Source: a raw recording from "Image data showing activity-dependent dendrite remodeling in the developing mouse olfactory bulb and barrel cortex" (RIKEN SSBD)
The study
The collection holds two-photon calcium recordings of the mouse olfactory bulb in the first postnatal week, when mitral cells prune their primary dendrites to a single glomerulus. Some have no stimulus; others are amyl acetate trials at P6 in a control pup or OSN-TeNT pups.

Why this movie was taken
It is one of several odour trials in living OSN-TeNT pups, whose olfactory sensory neurons express tetanus toxin light chain, a blocker of transmitter release. GCaMP6f is in mitral/tufted cells (dendrites; glomerular layer inferred). Left: fluorescence, grey. Right: dF/F of the same field, black (0 or less) through purple and orange to pale yellow (0.3 or more), against a running 120 s median, which can hide slow changes. One plane, 509 x 509 µm; 531 frames 1.128 s apart, each the mean of 2 scans, 0 to 599 s. Amyl acetate (1/1000 per the archive, 1 in 100 per the file name) was given for some tens of seconds at unknown times, so nothing can be assigned to it. Wakefulness is not recorded. Motion and bleaching are uncorrected: movement and focus drift affect both panels; fine speckle is noise.

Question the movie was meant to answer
In an OSN-TeNT pup, does mitral/tufted cell calcium change during an odour trial, and if so where and when?

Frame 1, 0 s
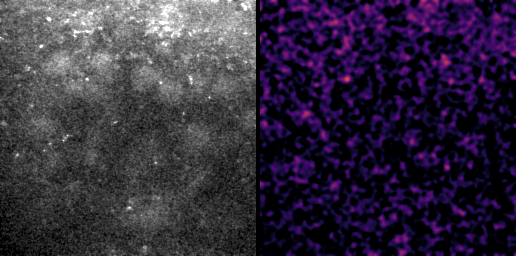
Mitral and tufted cells, the olfactory bulb's output neurons, carry GCaMP6f here, so the signal reports calcium in their dendrites. The hazy rounded patches, several tens of micrometres across, are probably dendritic tufts gathered in developing glomeruli, where each normally receives glutamate from sensory axons sharing one odorant receptor. That input depolarises the tuft, and calcium enters through NMDA receptors and voltage-gated channels. Neighbouring dendrites also excite one another through glutamate spillover and gap junctions, while periglomerular and granule cells inhibit them.

In the first postnatal week, mitral cells prune to a single primary dendrite. Other work shows that the bulb itself generates spontaneous activity that helps drive this, as waves across glomeruli at P1-2 and as a patchwork of separately active glomeruli from about P3 [PMC11873734]. In this pup, tetanus toxin light chain cleaves VAMP2 in the sensory neurons and so should block their vesicle release, while leaving release between mitral/tufted dendrites intact. The trial therefore asks whether amyl acetate can still reach these cells, and whether their own circuit stays active without that input.

At this moment dF/F is scattered speckle, with no patch rising as a unit. The whole field sits about 5% above baseline, tufts, gaps and the brightest edge alike, so this is better explained by the start of the scan than by calcium. The sharp bright specks do not stand out as active, and their identity is uncertain.

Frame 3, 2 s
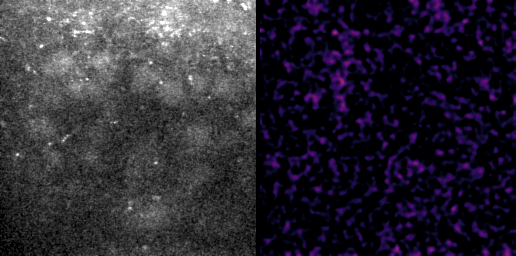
The mitral and tufted cells stay quiet over these two seconds: no dendritic tuft brightens as a unit, and nothing spreads from one glomerulus to its neighbours. The weak scatter of dF/F instead falls across most of the field between the first two frames, including the brightest edge. So broad and immediate a drop crosses glomerular boundaries, so it fits a small baseline, focus or movement change better than many tufts shedding calcium together. A faint cluster among the tufts nearer that edge is patchy, fills no tuft and is no stronger than the earlier flicker.

A strong synchronized burst would probably load a whole tuft with enough calcium to stand out even at about one frame per second, whereas isolated spikes or subthreshold input could pass unseen. Such a short silence cannot show that toxin-silenced sensory axons have left the circuit inactive, because spontaneous activity in the neonatal bulb is intermittent.

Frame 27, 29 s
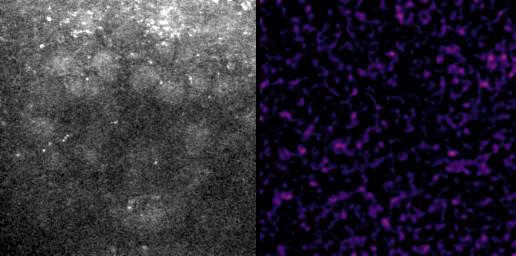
One stretch of dendritic tissue at the lateral border of the field is probably already active, while the other mitral/tufted cell tufts remain quiet up to 29 s. Near the upper part of that border, fluorescence stays steadily high, with dF/F about twice the field's typical level at several moments, though little of this clears the speckle. A signal held for tens of seconds would mean sustained or repeated calcium entry, because a single burst should decay in GCaMP6f within a few seconds. On its own, a steady level could equally be resting brightness, so a switch off or on is needed to tell them apart.

Elsewhere the hazy tufts hold their brightness while dF/F speckle reshuffles. A faint cluster at 20 s lies close to the one at 2 s, among the tufts near the brightest edge, but it does not persist and fills no tuft. The small patches at 25 and 29 s are equally weak.

A burst filling one of the larger, brighter tufts with a rise of about 10% would stand out even in a single frame, and none does. With odour timing unknown, this quiet could be lack of stimulus, blocked sensory release or a pause between spontaneous events.

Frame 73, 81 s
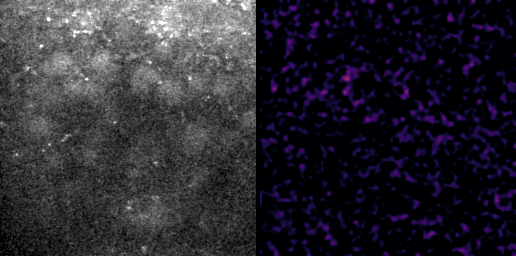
Dendrites at the lateral border of the field switch off and on again, the first clear local change in this trial. Near the upper part of that border, fluorescence falls by about 15% within several seconds around 30 s, stays low to about 55 s, returns at about 57 s and then fades by 80 s. The changing tissue is a hazy patch, about 40 µm along the border and 20 µm into the field, so it is probably one tuft cut off by the frame. Lateral drift over this period is slow and only about 1 µm, too little to move such a patch in and out of view. Sustained calcium entry that stops and resumes in one glomerulus is the better reading, although there is no calcium-independent marker to prove it.

The other tufts keep their resting glow, and no activity passes between neighbouring glomeruli. The faint dF/F cluster at 81 s surrounds a sharp speck between tufts and is not sustained.

Mutual excitation among the dendrites of one glomerulus could hold it active for tens of seconds and would not need sensory release. Because odour timing is unknown, odour-driven input cannot be excluded.

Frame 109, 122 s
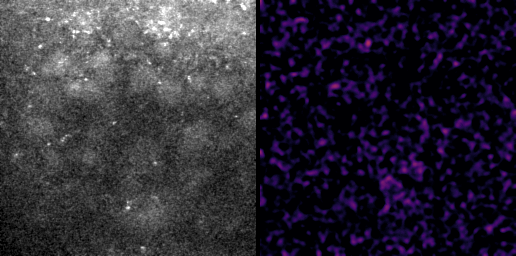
Dendrites in the dim tissue beside the isolated tuft, the one farthest from the brightest edge, become active towards 122 s. Fluorescence there climbs gradually by about 10% between about 90 and 120 s, in an elongated patch of roughly 100 by 40 µm that reaches from the isolated tuft toward the centre of the field. The diffuse dF/F rise at 122 s is the visible part of it, and the fainter, shifting patches at 108 and 115 s are the same region seen through speckle. The slow climb suggests sustained calcium entry, probably into one or two tufts too faint to be outlined well, rather than one burst.

Movement explains this poorly. The tissue slides smoothly by only about a micrometre, the surrounding tufts keep their brightness, and the rise stays in one place. Without a calcium-independent marker, a local change in focus cannot be ruled out completely.

The patch at the lateral border meanwhile stays low. Separate glomeruli that rise and fall at different times resemble the patchwork of spontaneous activity that other work finds in the bulb at this age [PMC11873734], though the odour could also have arrived here.

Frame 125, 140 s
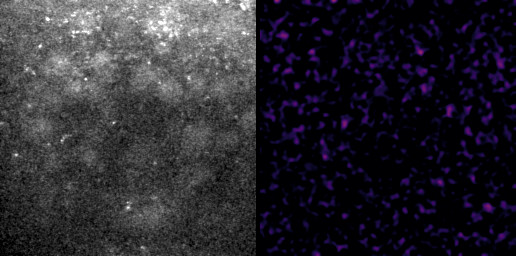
The dendrites beside the isolated tuft fall silent again. Their elongated patch stays raised until about 130 s, then drops by roughly 9% by about 137 s, and by 140 s that area is among the quietest in the field. In single frames the dF/F looks fragmented from 125 s onward, because a 10% rise in dim tissue is hardly larger than the speckle, but the mean fluorescence keeps its place and level until the drop. The event therefore lasted some tens of seconds, which requires continued or repeated calcium entry.

The strongest point, at 125 s, is a sharp speck at the upper end of this patch, and it dims along with the patch after 130 s while specks elsewhere do not change together. It may be a process of the same active dendrites.

The isolated tuft itself does not fill, and the other tufts hold their resting glow. Activity thus stayed within one small region and recruited no neighbour, so there is no network-wide burst. Odour timing being unknown, the event cannot be assigned either to stimulus or to spontaneous drive.

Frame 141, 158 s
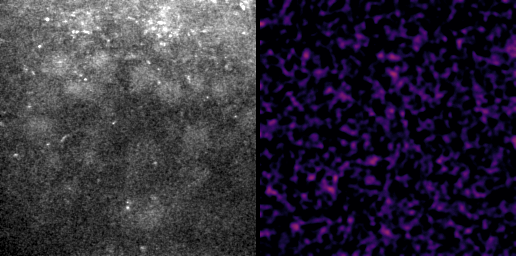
The tuft at the lateral border of the field starts to become active again. Its fluorescence begins to rise at about 141 s and by 158 s is roughly 15-20% higher than at 130-135 s, an increase confined to the same hazy patch that was active early in the trial. Over the same time the lower tufts of a group near the brightest edge brighten by a few per cent relative to their surroundings. That may be modest calcium entry there too, but it is close to the limit of what can be separated from noise. The elongated patch beside the isolated tuft stays low, so the active glomerulus has changed.

The denser dF/F at 146 and 158 s is a different matter. Each time the weak signal thickens over tufts and the dim tissue between them alike, by about 2-4%, and the first rise has eased by 149 s. A network wave or odour-driven input should load the tufts more than the gaps, so a small baseline or movement change fits better.

A few blotches at 153 s at the lower margin of a tuft toward the dim centre fragment by 155 s, so they do not show lasting recruitment.

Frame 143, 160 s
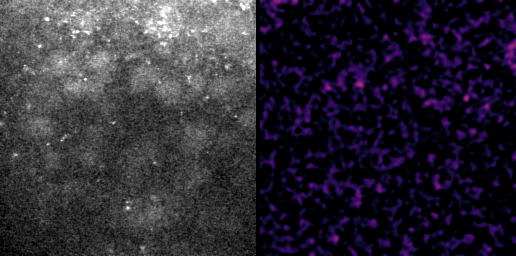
The tuft at the lateral border is the one clearly active place at this moment. Its dF/F persists across all three frames at about 6%, four times the field's typical level and as strong as anything of that size in view. Sharp specks and tissue beside it do not change in step, so calcium held high in part of a glomerulus is a better explanation than movement.

Elsewhere only weak, brief signs appear. At 159 s a loose dF/F cluster lies over the lower tuft of a group near the brightest edge, with another blotch just outside it. By 160 s most has faded, leaving one small point at the tuft's flank and a faint haze toward the tuft above. This lower tuft has been slightly brighter than its surroundings for some seconds, so weak excitation is possible, but its upper neighbours do not follow.

The broad rise at 158 s has thinned by 160 s while the tufts keep their resting glow, fitting a baseline change better than network recruitment. Sustained activity confined to one glomerulus can arise from mutual excitation among its own dendrites, but sensory drive cannot be excluded.

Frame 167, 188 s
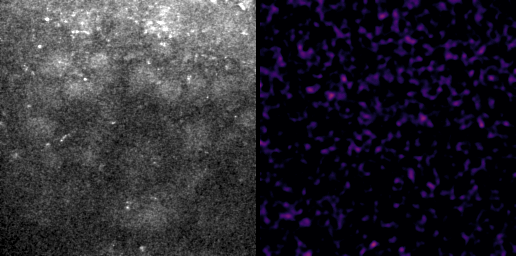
The tuft at the lateral border remains active throughout, from 160 to 188 s. Its fluorescence stays about 15-20% above the level at 130-135 s, easing slightly at 180-186 s, and its dF/F looks ragged only because speckle is superimposed and the running baseline begins to absorb a long plateau. Holding calcium high for half a minute requires continued or repeated depolarisation, since one burst should decay in GCaMP6f within a few seconds. Glutamate released among the dendrites of one glomerulus could supply it without sensory axons. The position of the tissue changes by less than a micrometre, so the border patch is not simply tissue sliding into view.

The lower tufts of the group near the brightest edge also stay about 4-5% brighter than their surroundings, a weak but steady elevation that may be modest calcium loading. The small point at one flank is gone by 165 s and does not recur.

The remaining tufts hold their resting glow and none follows. Prolonged, glomerulus-restricted activity with silent neighbours argues against a wave or a broad odour response.

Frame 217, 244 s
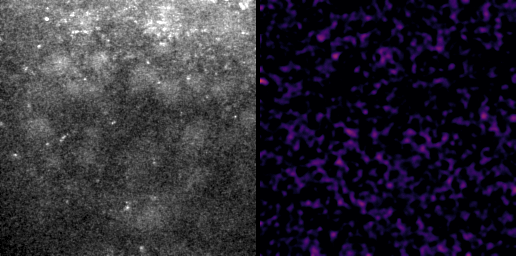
The active tuft at the lateral border switches off abruptly. Its fluorescence is at its highest at about 198 s, then falls by about 20% between 200 and 204 s and stays low through 244 s. The patch that changes is the same 40 by 20 µm one throughout, lateral drift during the fall is far below a micrometre, and the bright specks around it barely change. A plateau of about 45 s that ends in a few seconds is best explained by collapse of self-sustained excitation in that glomerulus, perhaps through inhibition or depletion of transmitter, although neither is visible here.

The lower tufts of the group near the brightest edge lose their slight elevation, roughly 5-7%, between about 200 and 211 s. Loss of a shared drive is possible. A small focus change in this period makes that weaker evidence than the border event.

A compact dF/F cluster between the two upper tufts of that group at 197 s is smaller at 207 s and gone from 216 to 235 s. From 235 s dF/F thickens over tufts and gaps alike, mostly away from the brightest edge by 244 s, as a baseline change would produce. No tuft has replaced the border one.

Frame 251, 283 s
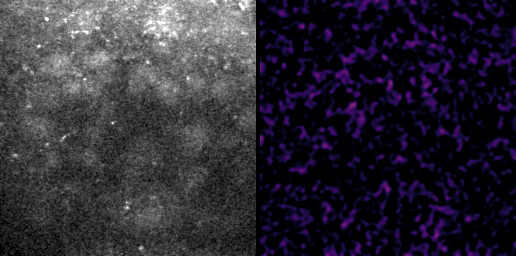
The tuft at the lateral border becomes active for another time. Its fluorescence starts to climb at about 250 s and by 283 s has risen about 20%, back to the level of the plateau that ended at 200 s. The climb takes some thirty seconds, whereas the last plateau ended within a few, so excitation here seems to build up slowly and fail quickly. It returns to the same patch and to much the same level, which suggests a recurring state of that glomerulus's dendrites rather than chance movement. The tissue is nearly still at this time.

The other tufts remain quiet. The broad dF/F rise at 244 s has thinned by 251 s while their glow is unchanged, so it fits a baseline change better than network recruitment. The small point between the two upper tufts near the brightest edge does not recur in place.

At 283 s a loose chain of weak dF/F runs along the lower side of that group and into the dim tissue beyond it. It crosses tuft margins, fills no tuft and has no matching precursor at 276 s, so noise is at least as likely as calcium in fine dendrites.

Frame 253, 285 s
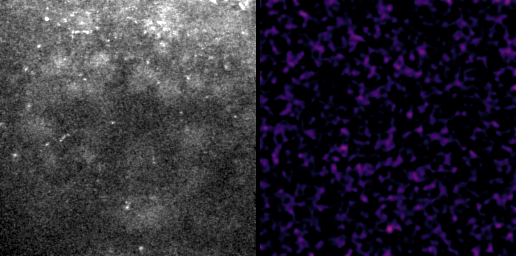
The tuft at the lateral border stays active, with dF/F there still about three to four times the field's typical level at 285 s. It is the only place where signal keeps the same position across these moments.

The loose chain of weak dF/F seen at 283 s fails that test. By 284 s it has broken into unrelated fragments, and by 285 s much of its course below the tufts near the brightest edge is dark. Sustained excitation of those dendrites should have kept the same outline. A very brief, small calcium event could decay in GCaMP6f within about a second, but noise is the simpler reading.

Small points appear along the far margin of the isolated tuft at 284 and 285 s, but they lie some tens of micrometres apart, so they do not show one dendrite staying active. The isolated tuft does not fill with signal. Activity therefore remains restricted to one glomerulus at the edge of view, with no spread to its neighbours.

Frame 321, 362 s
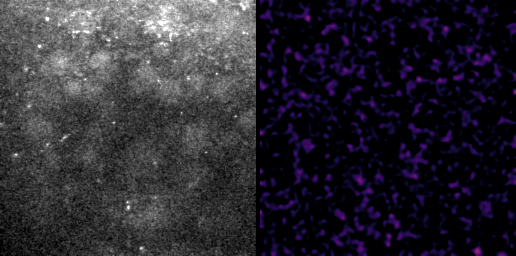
Activity passes from one glomerular territory to another, though not visibly by spread. The border tuft holds its plateau until about 330 s, some 50 s at full level, and then falls by about 15% between 331 and 338 s. At nearly the same time, between about 328 and 341 s, the elongated patch beside the isolated tuft rises by about 8% and stays up through 362 s, in the same outline it filled at 122 s. The two lie more than 300 µm apart and nothing lights up between them, so this could be a release from shared inhibition or simply coincidence. The long, place-specific plateaus again resemble patchwork spontaneous activity generated within the bulb.

The bright tufts near the edge stay quiet. A compact dF/F point appears between an upper and a lower tuft at 323 s, and a ragged cluster lies over the lower tuft at 336 s and is gone by 349 s. Neither fills a tuft.

No larger tuft brightens briefly by as much as 10% in any frame here, so a strong short burst, such as a brisk odour response might give, was not merely overlooked. Slow rises are better seen in the fluorescence than in dF/F, whose running baseline absorbs them.

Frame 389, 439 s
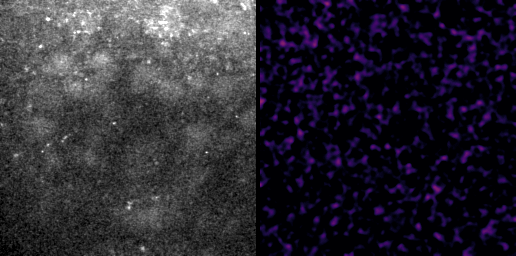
The dendrites beside the isolated tuft switch off and then on again. Their elongated patch stays raised to about 392 s, falls by about 7% by 403 s, remains low until about 432 s and begins to climb again at 437-439 s. Its earlier plateau thus lasted about a minute, and the tissue's texture does not change unusually at either step, which favours calcium over focus.

During that pause, another tuft is weakly active. In the group next to the one with two upper tufts, a tuft near the brightest edge rises by about 4% from about 420 to 435 s, strongest at 426-428 s along its side facing that neighbouring group. The loose dF/F at 426 s is part of this. It is small, but it lasts many frames and covers much of the tuft, so modest calcium entry is plausible.

A compact patch at 400 s beside the thread-like process is gone at 413 s and cannot be interpreted. The border tuft stays low, and the other tufts keep their resting glow. Different glomeruli therefore take turns rather than fire together, which argues against a strong common input.

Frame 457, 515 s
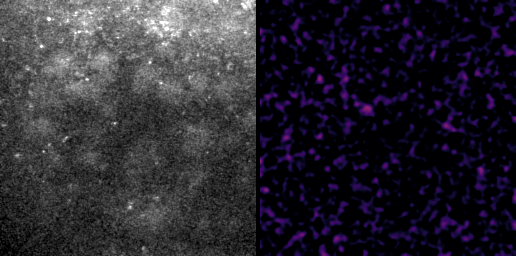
The dendrites beside the isolated tuft are active for most of this interval. Their elongated patch reaches its high level by about 443-448 s, roughly 10% above the level before 432 s, and holds it for about a minute before easing slightly at 515 s. The dF/F thickening at 465 s, between the faint central tissue and the tuft to its side, overlies this patch and is its most visible moment. It looks dispersed by 477 s only in the speckled dF/F, since the fluorescence has not dropped. A plateau returning to the same outline for the third time points to a recurrent state of those mitral/tufted dendrites, probably maintained by their own glutamate release.

A compact dF/F patch at 515 s lies in the dim tissue just beyond the lower margin of the tuft group near the brightest edge, and has no matching precursor at 503 s. Brief calcium entry into a few dendrites is possible, but it fills no tuft and would need to persist.

The border tuft stays low and the brighter tufts keep their resting glow, so the activity remains local. The tissue slides sideways slowly and does not follow the plateau.

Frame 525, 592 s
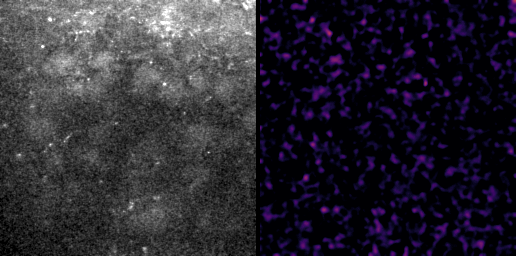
The dendrites beside the isolated tuft pause and resume once more. Their patch dips by about 5% at roughly 520-537 s, recovers by about 556 s and stays high to 592 s. The dip is shallower than the earlier ones, so it could be partial loss of activity rather than a full switch-off. Because the patch has now been high for much of two minutes, the running baseline absorbs it and dF/F no longer shows it clearly.

The compact patch from 515 s is gone by 528 s and does not recur in place. If it was calcium, it was one brief event in a few dendrites. Loose dF/F over and between the tufts of the same group at 541 and 592 s fills no tuft.

The small point at 580 and 592 s sits on a sharp speck in the neighbouring tuft group. The tissue slides sideways faster in this last part, by about 2 µm, and a bright point displaced against its own baseline would look like this.

The bright tufts near the edge, the border tuft and the isolated tuft show no strong recruitment. Activity persists, but weakly and in one place, and odour timing is too uncertain to link any of it to amyl acetate.

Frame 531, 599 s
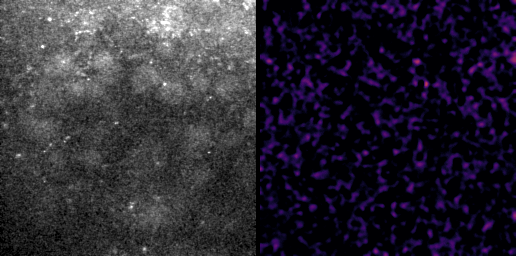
The recording ends with no new tuft recruited. The patch beside the isolated tuft is still at its raised fluorescence, but it has been so for long enough that dF/F hardly shows it. Between 592 and 599 s no other tuft fills with calcium. The loose dF/F over the tuft group near the brightest edge has broken up by 593 s, so it was not sustained excitation of that glomerulus. A wider thickening at 594 s, about 2-3%, covers tufts and gaps alike and soon thins, favouring a baseline change.

The small point in the neighbouring group does persist, strongest at 597 s. It hugs one flank of a sharp speck, as the sideways slide of the tissue would produce, though lasting calcium in a small process is possible. A new point at 599 s also lies beside a speck. The tuft at the lateral border shows raised dF/F in the last frame, but its fluorescence is well below its earlier plateaus and no later frame tests it.

Mitral and tufted dendrites in this pup were therefore not silent, but their activity was slow, weak and local. Whether any of it was odour-driven remains open.

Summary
Mitral and tufted cells receive glutamate from sensory axons in glomeruli. There, depolarisation lets calcium into their dendritic tufts, and neighbouring dendrites can excite one another through glutamate spillover and gap junctions. In this pup, the toxin should block sensory release, leaving mainly the bulb's own circuit to drive them.

Over 599 s, most tufts kept their resting glow, but two places switched between a low and a high level that each lasted tens of seconds. A tuft cut by the lateral border of the field was high at the start and fell by about 15% at 30 s. It was raised again at about 57-75 s. It then rose from about 141 s, held to 200 s, and fell about 20% within some 4 s. A last plateau built up from about 250 s and ended at 331-338 s. An elongated patch beside the isolated tuft, roughly 100 by 40 µm, rose 8-10% at about 110-130 s, 335-392 s and 440-515 s, and after a dip at 520-537 s stayed high to the end. These are probably calcium plateaus: drift was smooth, at most about 7 µm across the trial, and nearby specks and tufts did not step with them. Weaker candidates are the lower tufts of one group near the brightest edge (about 140-200 s, 4-7%) and one tuft of the next group (about 420-435 s, 4%). Broader rises of 2-4%, as at 146, 158 and 594 s, covered tufts and gaps alike and favour baseline changes.

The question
This movie answers the question partly. Calcium does probably change in an OSN-TeNT pup, slowly and in separate glomerular territories at different times, with no wave and no common response. The steps at 200 s and 331-338 s in the border tuft, and at 331-341, 393-403 and 433-443 s in the patch beside the isolated tuft, are the clearest. In another trial of the same pup, both places switch on and off too, at other times, which supports a recurrent local state. The larger, bright tufts show no brief rise of 10% or more in any frame, so a strong, fast response in them is unlikely. The dF/F panel hides much of this because its running baseline absorbs long plateaus. Odour timing is unknown, no control pup's trial was examined and there is no calcium-independent marker, so the plateaus cannot be called odour-driven or odour-independent, and the lack of a common response cannot be credited to the toxin.

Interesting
1. Two territories hold calcium high for about 20-80 s and then drop, in the same outlines each time. In awake neonates, spontaneous activity from about P3 is a glomerulus-specific patchwork made by dendro-dendritic glutamate release within the bulb [PMC11873734]. These plateaus could be that activity persisting without sensory release, but they are longer than a single burst and the amplitudes are small. Imaging with a calcium-independent marker, then glutamate-receptor or gap-junction blockers, compared with control littermates, would test it.

2. At 331-338 s the border tuft falls while the patch beside the isolated tuft rises, more than 300 µm away. Lateral inhibition between glomeruli could link them. Confidence is low, because the border tuft's fall at 200 s had no such partner. Many more transitions, recorded before and after blocking GABA-A receptors, would show whether they alternate.

3. The tufts remain discrete patches from 0 to 599 s. Mitral/tufted dendrites may therefore still gather into glomeruli when sensory release is blocked. The persistence is clear, but normal anatomy is uncertain. Glomerular markers and sparse dendrite labelling, compared with control littermates, would test it.

